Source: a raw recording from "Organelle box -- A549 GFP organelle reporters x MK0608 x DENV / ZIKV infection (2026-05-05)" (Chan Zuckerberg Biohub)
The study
Live human A549 lung adenocarcinoma cells carry one GFP organelle marker (SEC61B, TOMM20 or G3BP1) and one mCherry virus reporter. They are left uninfected or infected with dengue (DENV) or Zika virus, with the replication inhibitor MK-0608 or its solvent DMSO.

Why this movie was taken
It is one of 16 fields from well B2, uninfected with DMSO, a control for the infected and drug-treated wells. It was not chosen for any event; fields of one well may overlap and are not independent replicates. Top left: GFP-SEC61B, marking endoplasmic reticulum (maximum projection, perhaps not the whole cell depth). Top right: label-free phase, one plane. Bottom left: mCherry pAL40, a DENV infection sensor; from general knowledge, such sensors are ER-anchored and move into the nucleus when cut by viral protease. Bottom right: merge, GFP green, mCherry magenta. Spinning-disk confocal, 0.353 µm per pixel. Only 4 frames, at 0, 6, 12 and 18 h after the first, so cells can move, divide or detach unseen. Fluorescence has gamma 0.7 and fixed contrast; the brightest parts can saturate. Bleaching, drift and focus are uncorrected.

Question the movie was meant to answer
Without virus or antiviral, what do the cells, the ER marker and the sensor look like over 18 h, and does anything change?

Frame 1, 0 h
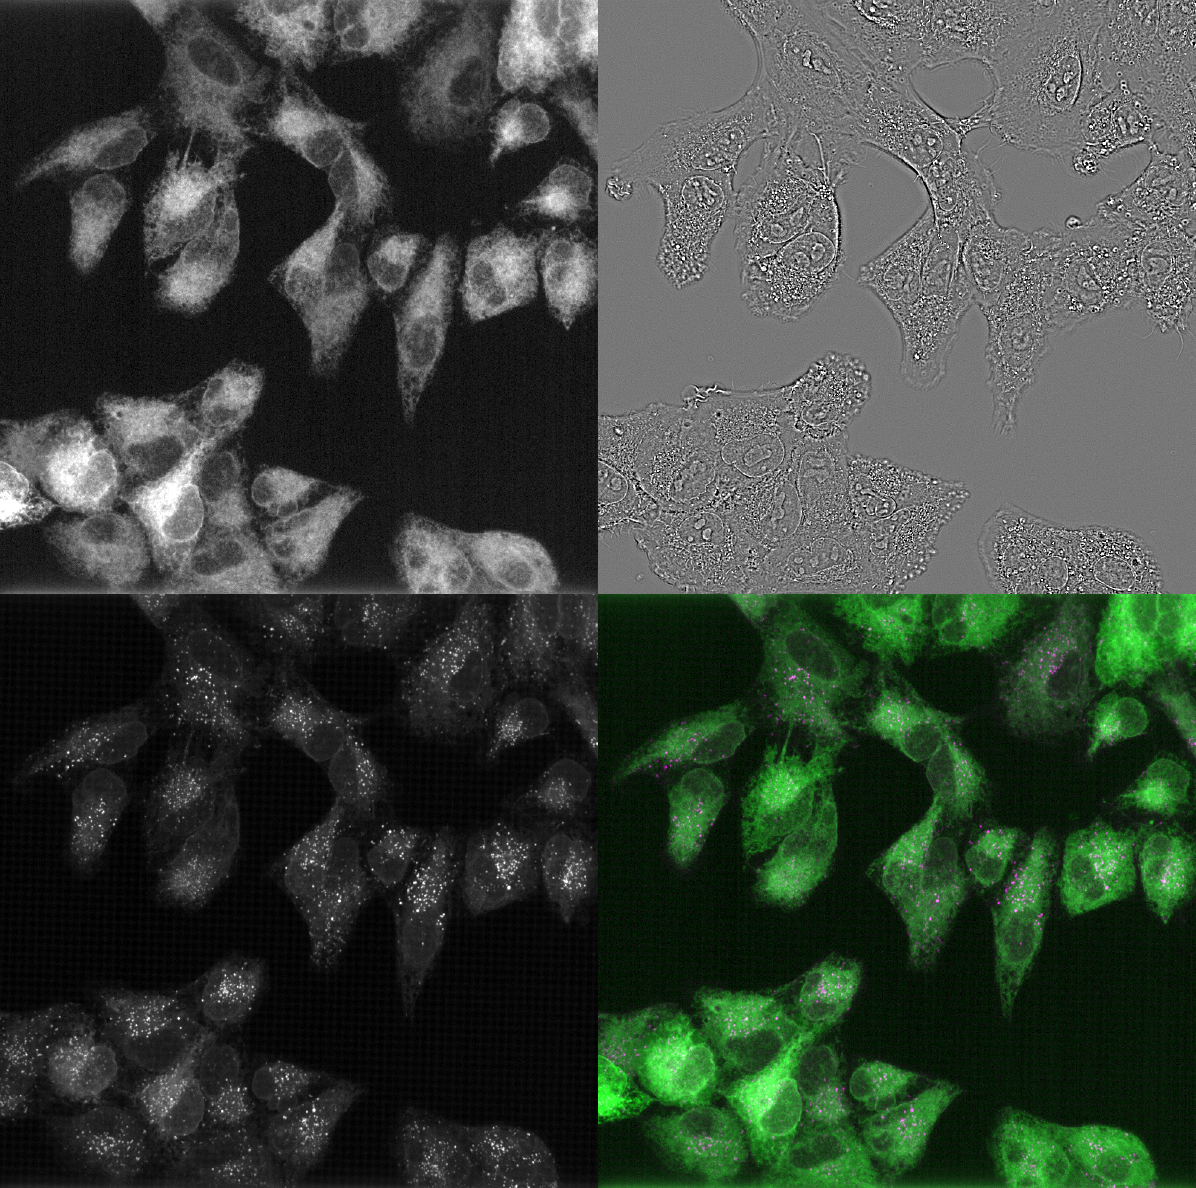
These A549 cells are epithelial-like lung tumour cells growing as loose islands, with open substrate still to fill. SEC61B, a subunit of the channel that passes new proteins into the ER, traces one continuous membrane system: a rim around each nucleus, dense ER beside it, and a lacier network toward the thin cell edges. Its brightness differs several-fold between neighbours, probably from unequal reporter expression and cell thickness.

Dengue and Zika remodel this same ER into replication compartments, and the viral protease cuts substrates at its membrane. In sensors like pAL40, that cut is expected to free mCherry to enter the nucleus. With neither virus nor inhibitor, this well shows how the ER and the uncut sensor behave over 18 h.

At the start the sensor looks uncut: nuclei are not filled with mCherry, and a faint ER-like haze with nuclear rims fits membrane anchoring. Most cells also carry bright mCherry puncta, often clustered beside the nucleus. They may be lysosomes, where mCherry resists degradation, or sensor aggregates; without virus, they cannot be read as infection. Phase shows spread, attached cells with clear nucleoli and granular cytoplasm, and no obvious mitotic rounding or widespread death.

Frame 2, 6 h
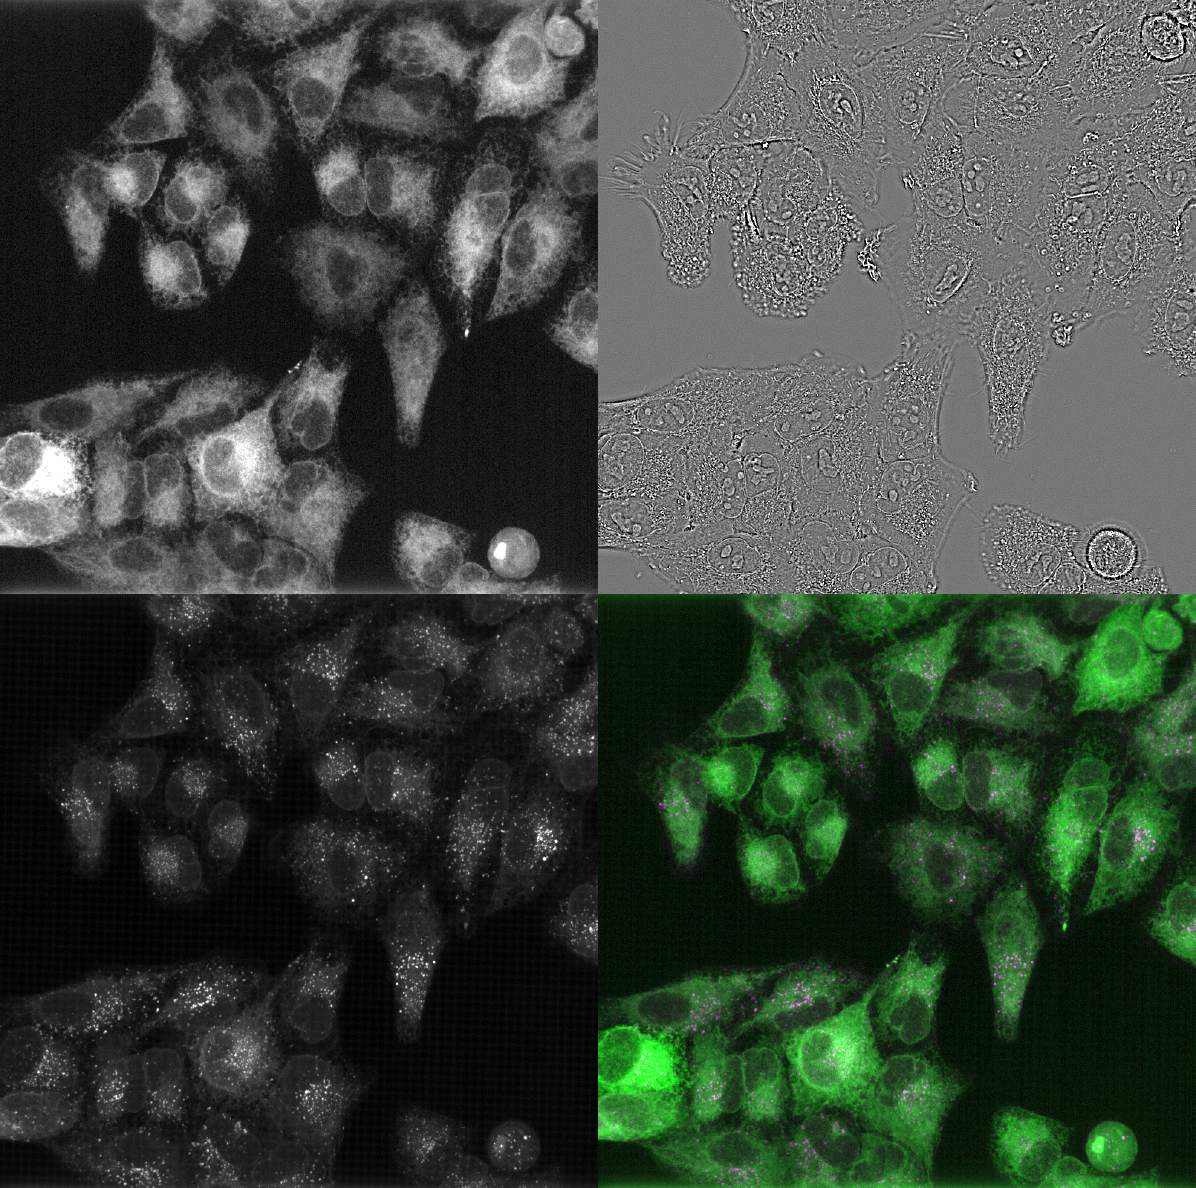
The A549 cells are migrating and spreading, so the loose islands are knitting into a more continuous sheet: covered substrate rises from roughly two-thirds to three-quarters of the field. In phase, thin cell margins now cover most of the gaps within the upper island, and one spread cell bridges to the lower island. Fine trailing fibres at one cell edge, and a tapered tail ending in a bright SEC61B spot, fit rear retraction during crawling.

That tailed cell seems to be binucleate. Two nuclei, each with nucleoli in phase, press together along one straight membrane line, and a single ER mass lies beside both. Late daughters still in contact remain possible without a plasma-membrane label. Other small neighbours with abutting nuclei may be recent daughters, but six hours is too long to trace parentage.

Two cells are now rounded. The one at the edge of the small separate group holds a compact, off-centre SEC61B mass and sensor puncta; neither shows a clear metaphase plate, so mitosis, detachment and early death all remain possible.

Elsewhere the ER keeps its nuclear rims and peripheral lace, with no consistent remodelling. Sensor mCherry still does not fill the nuclei of spread cells, as expected without viral protease. Its puncta persist, often beside the nucleus, making them a baseline feature of these cells.

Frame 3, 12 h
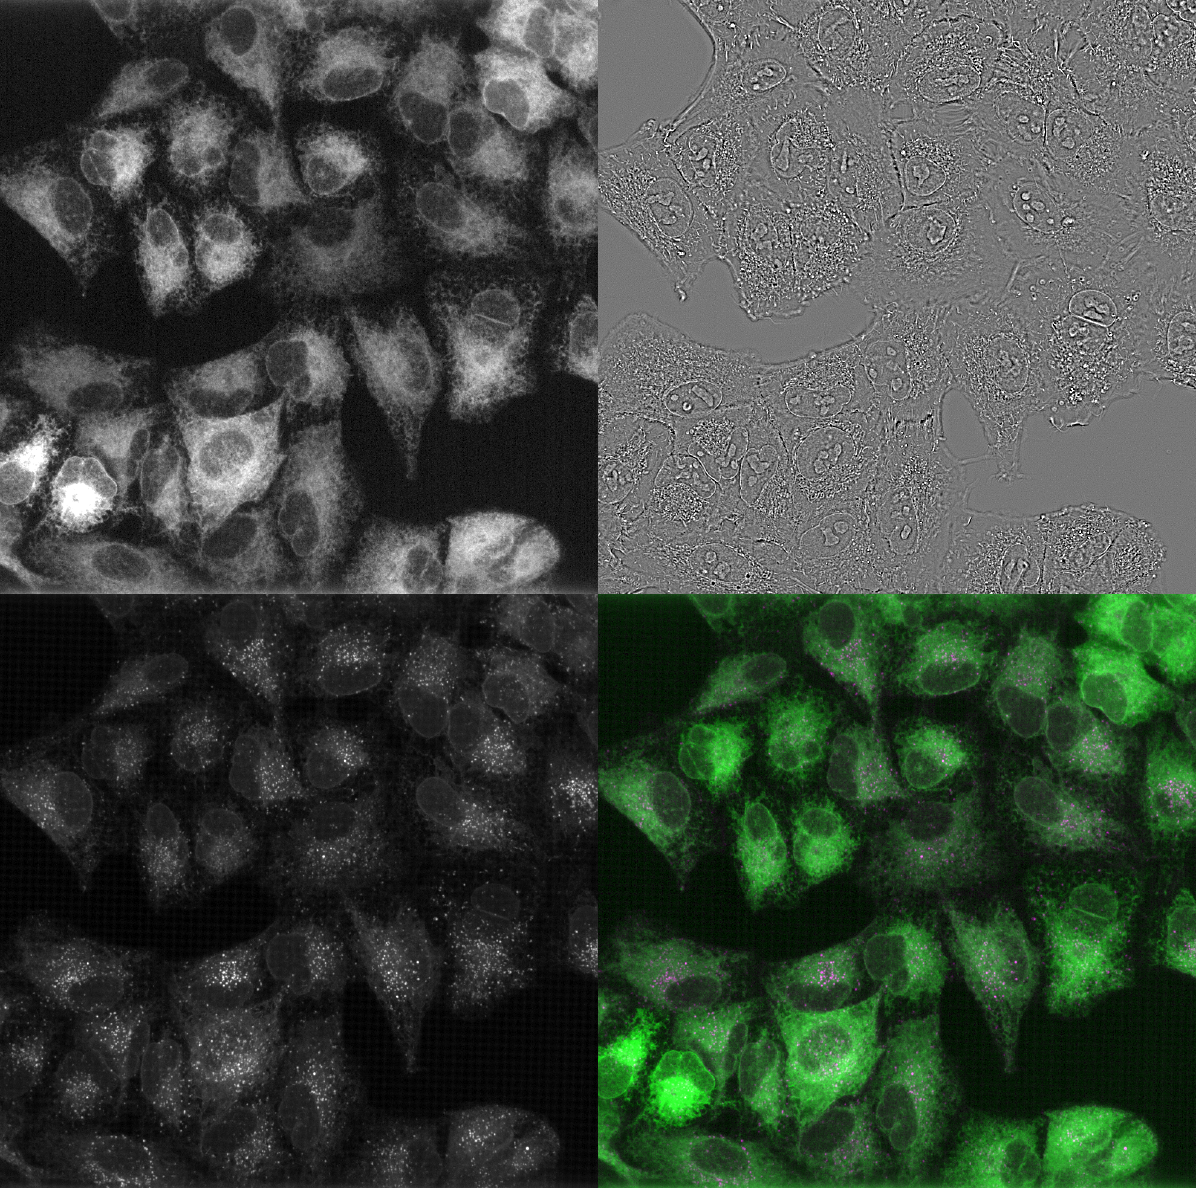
The A549 cells keep closing the gaps, and now cover about 86% of the field: the narrow bridge between upper and lower islands has widened into a broad junction of spread cells, leaving open substrate on either side. The tapered cell between them has broadened but keeps a thin tail, so crawling and spreading continue together.

Neither rounded cell from 6 h is still visible as such. Where the one beside the small separate group lay, SEC61B-bright cytoplasm is now attached and spread as two bodies. A SEC61B-poor cleft and a border in phase part them, and each holds its own cluster of sensor puncta. That favours mitosis followed by respreading over death, though the division itself was unseen, the second nucleus is hard to outline, and a neighbour could have moved in.

The cell that had the bright SEC61B tail has probably lost it and broadened. It still shows the straight membrane line between its two nuclei, beside one shared ER mass, so a stable binucleate state now looks likelier than two daughters about to part.

ER architecture is otherwise unchanged, and sensor mCherry still does not fill nuclei. Its puncta persist, but the brightest have lost about a third of their intensity since 0 h while the diffuse ER-like haze has not dimmed. That argues against uniform bleaching of the sensor; turnover, dilution by division, or bleaching of an old, slowly replaced pool could explain it.

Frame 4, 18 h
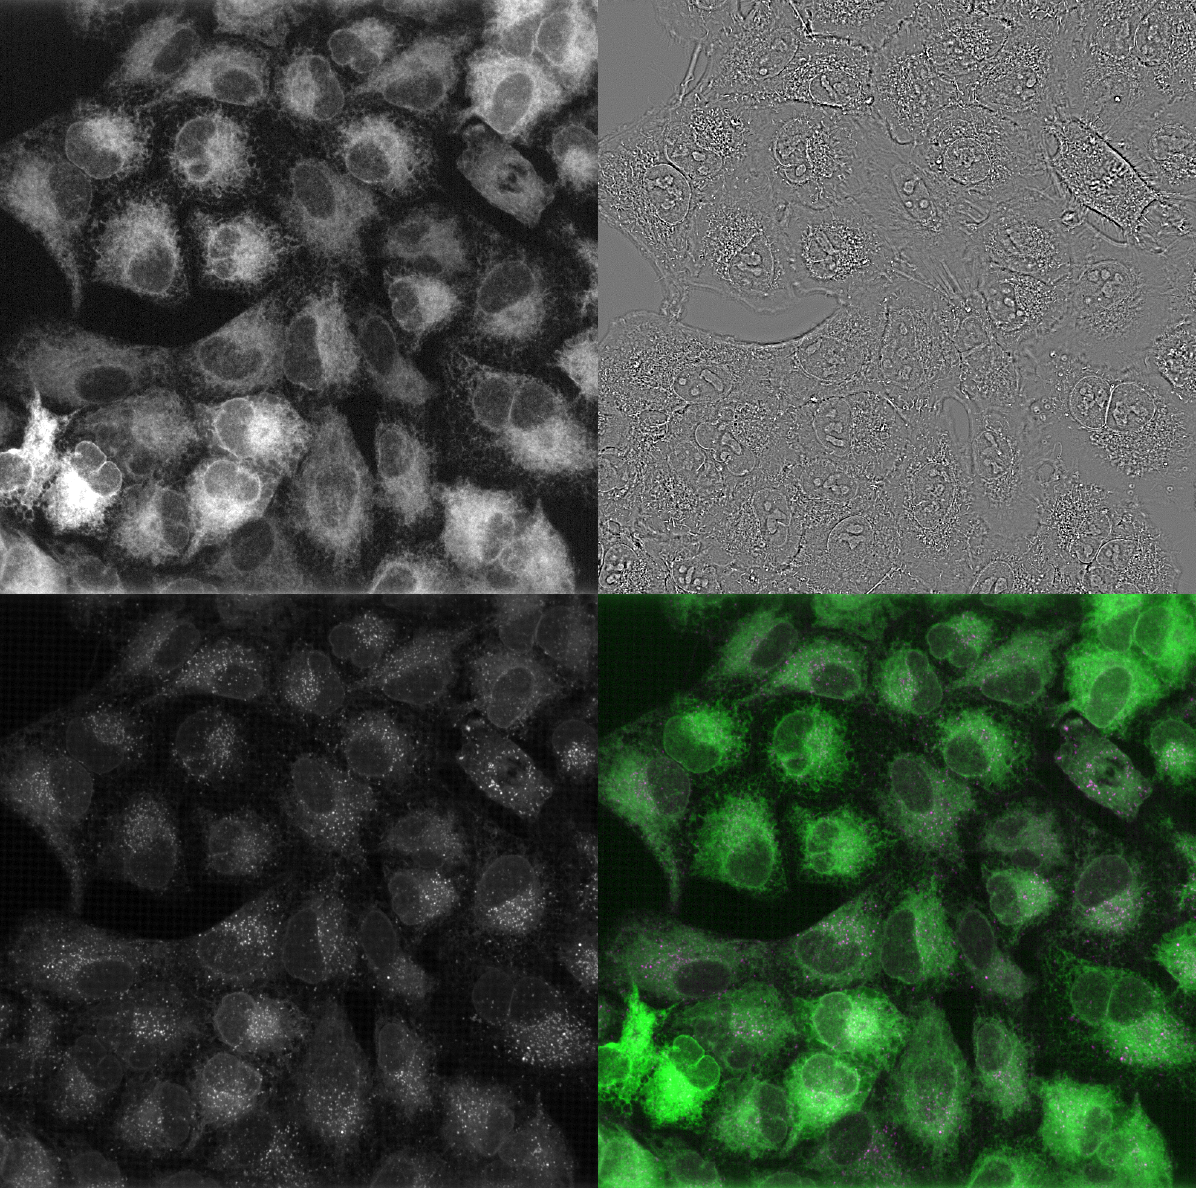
One A549 cell among the upper neighbours now appears to be in mitosis, the clearest sign yet that this culture is dividing. It has pulled in to a sharp-edged block, its SEC61B nuclear rim is gone, and ER surrounds an irregular central patch that excludes both markers. In other human cells the mitotic spindle occupies a zone free of ER [PMC10336565], so the patch fits envelope breakdown, probably around prometaphase. Rounded cells in other fields of this well show similar ER-free patches, one of them plate-like, which makes a contracting, dying cell less likely, although there is no DNA label. The sensor's exclusion there also fits uncut, membrane-anchored mCherry.

Where SEC61B-bright cytoplasm had respread, two attached cells now sit side by side with nuclei on either side of their border, strengthening the reading of an unseen division. The probable binucleate cell still holds two full nuclei pressed together beside one ER mass. Several other nuclei, including one in the brightest SEC61B cell, look lobed beside dense ER. Lobed nuclei were present earlier too, so they belong to this uninfected baseline.

Crawling cells have narrowed the open gaps further, and cover about 94% of the field. Interphase ER keeps its rims and lace. Sensor puncta persist but are dimmer again, while diffuse mCherry is no weaker and does not fill nuclei: over 18 h, shape, crowding and puncta brightness change, but infection-like signalling does not appear.

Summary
A549 cells divide and crawl while keeping one continuous ER, which SEC61B traces from the nuclear rim through dense perinuclear membrane to thin peripheral lace. At 0 h the cells form loose islands covering roughly two-thirds of the field. By 6 h they have spread across many gaps, one spread cell bridges the two main islands, and two cells are rounded. By 12 h the islands join broadly, and SEC61B-bright cytoplasm has respread as two bodies where one rounded cell had been; by 18 h these are two adjacent cells, suggesting an unseen division. The sheet then covers about 94% of the field. One contracted cell has lost its nuclear rim, and ER surrounds a marker-free patch, probably early mitosis, though dying is not excluded. Growth and crawling together probably close the gaps, but six-hour intervals cannot apportion them.

The sensor keeps a faint ER-like haze, nuclear rims and cytoplasmic puncta throughout. Spread cells never fill their nuclei with mCherry, as expected if no viral protease releases it from the membrane.

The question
Uninfected, DMSO-treated cells stay mostly attached, become more crowded and probably divide. Their interphase ER keeps its rims and lace at 0, 6, 12 and 18 h, with several-fold brightness differences between cells. A weak sensor haze over nuclei stays at roughly 0.6–0.8 of the nearby cytoplasm in all four frames, with no upward trend, while puncta are present from the start. What changes is cell shape, position, crowding and puncta brightness.

The movie answers clearly for overall appearance and for the absence of infection-like nuclear mCherry. A comparable ER-anchored sensor in other cells began entering nuclei about 8 h after dengue infection and did not rise in uninfected cells [PMC9640912], so 18 h is a useful control span. It answers only partly for change: brief events and cell lineages are lost between frames, and this single field cannot show that the sensor responds to virus or isolate DMSO's effect.

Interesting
1. One cell probably stays binucleate. Two nuclei meet along a straight line, beside one shared ER mass, at 6, 12 and 18 h. Failed cytokinesis or cell fusion could explain this; late separation remains possible. Confidence is moderate. DNA and plasma-membrane labels imaged every 10 minutes would distinguish these.

2. Many nuclei are lobed, commonly beside dense ER. Some are lobed from the start, so an increase by 18 h is unproven. Crowding, centrosome-side indentation or faulty mitosis could deform them. I am confident of the lobes but not of any increase. Lamin and centrosome staining, with counts across densities and in unimaged wells, would test this and reveal any phototoxicity.

3. Sensor puncta cluster beside nuclei, and the brightest lose roughly a third or more of their intensity over 18 h while the diffuse haze does not fade. The same trend appears in three other fields of this well and in one uninfected MK-0608 field, so it belongs to the uninfected baseline. Uniform bleaching of the sensor does not fit; lysosomal turnover, dilution by division, or selective bleaching of an old, slowly replaced pool could. They may be lysosomes holding degradation-resistant mCherry, or aggregates. Dimming is clear, but its cause and the puncta's identity are not. LAMP1 staining, lysosomal protease inhibition and a bleaching control would help, and would show whether puncta could confound infection scoring.

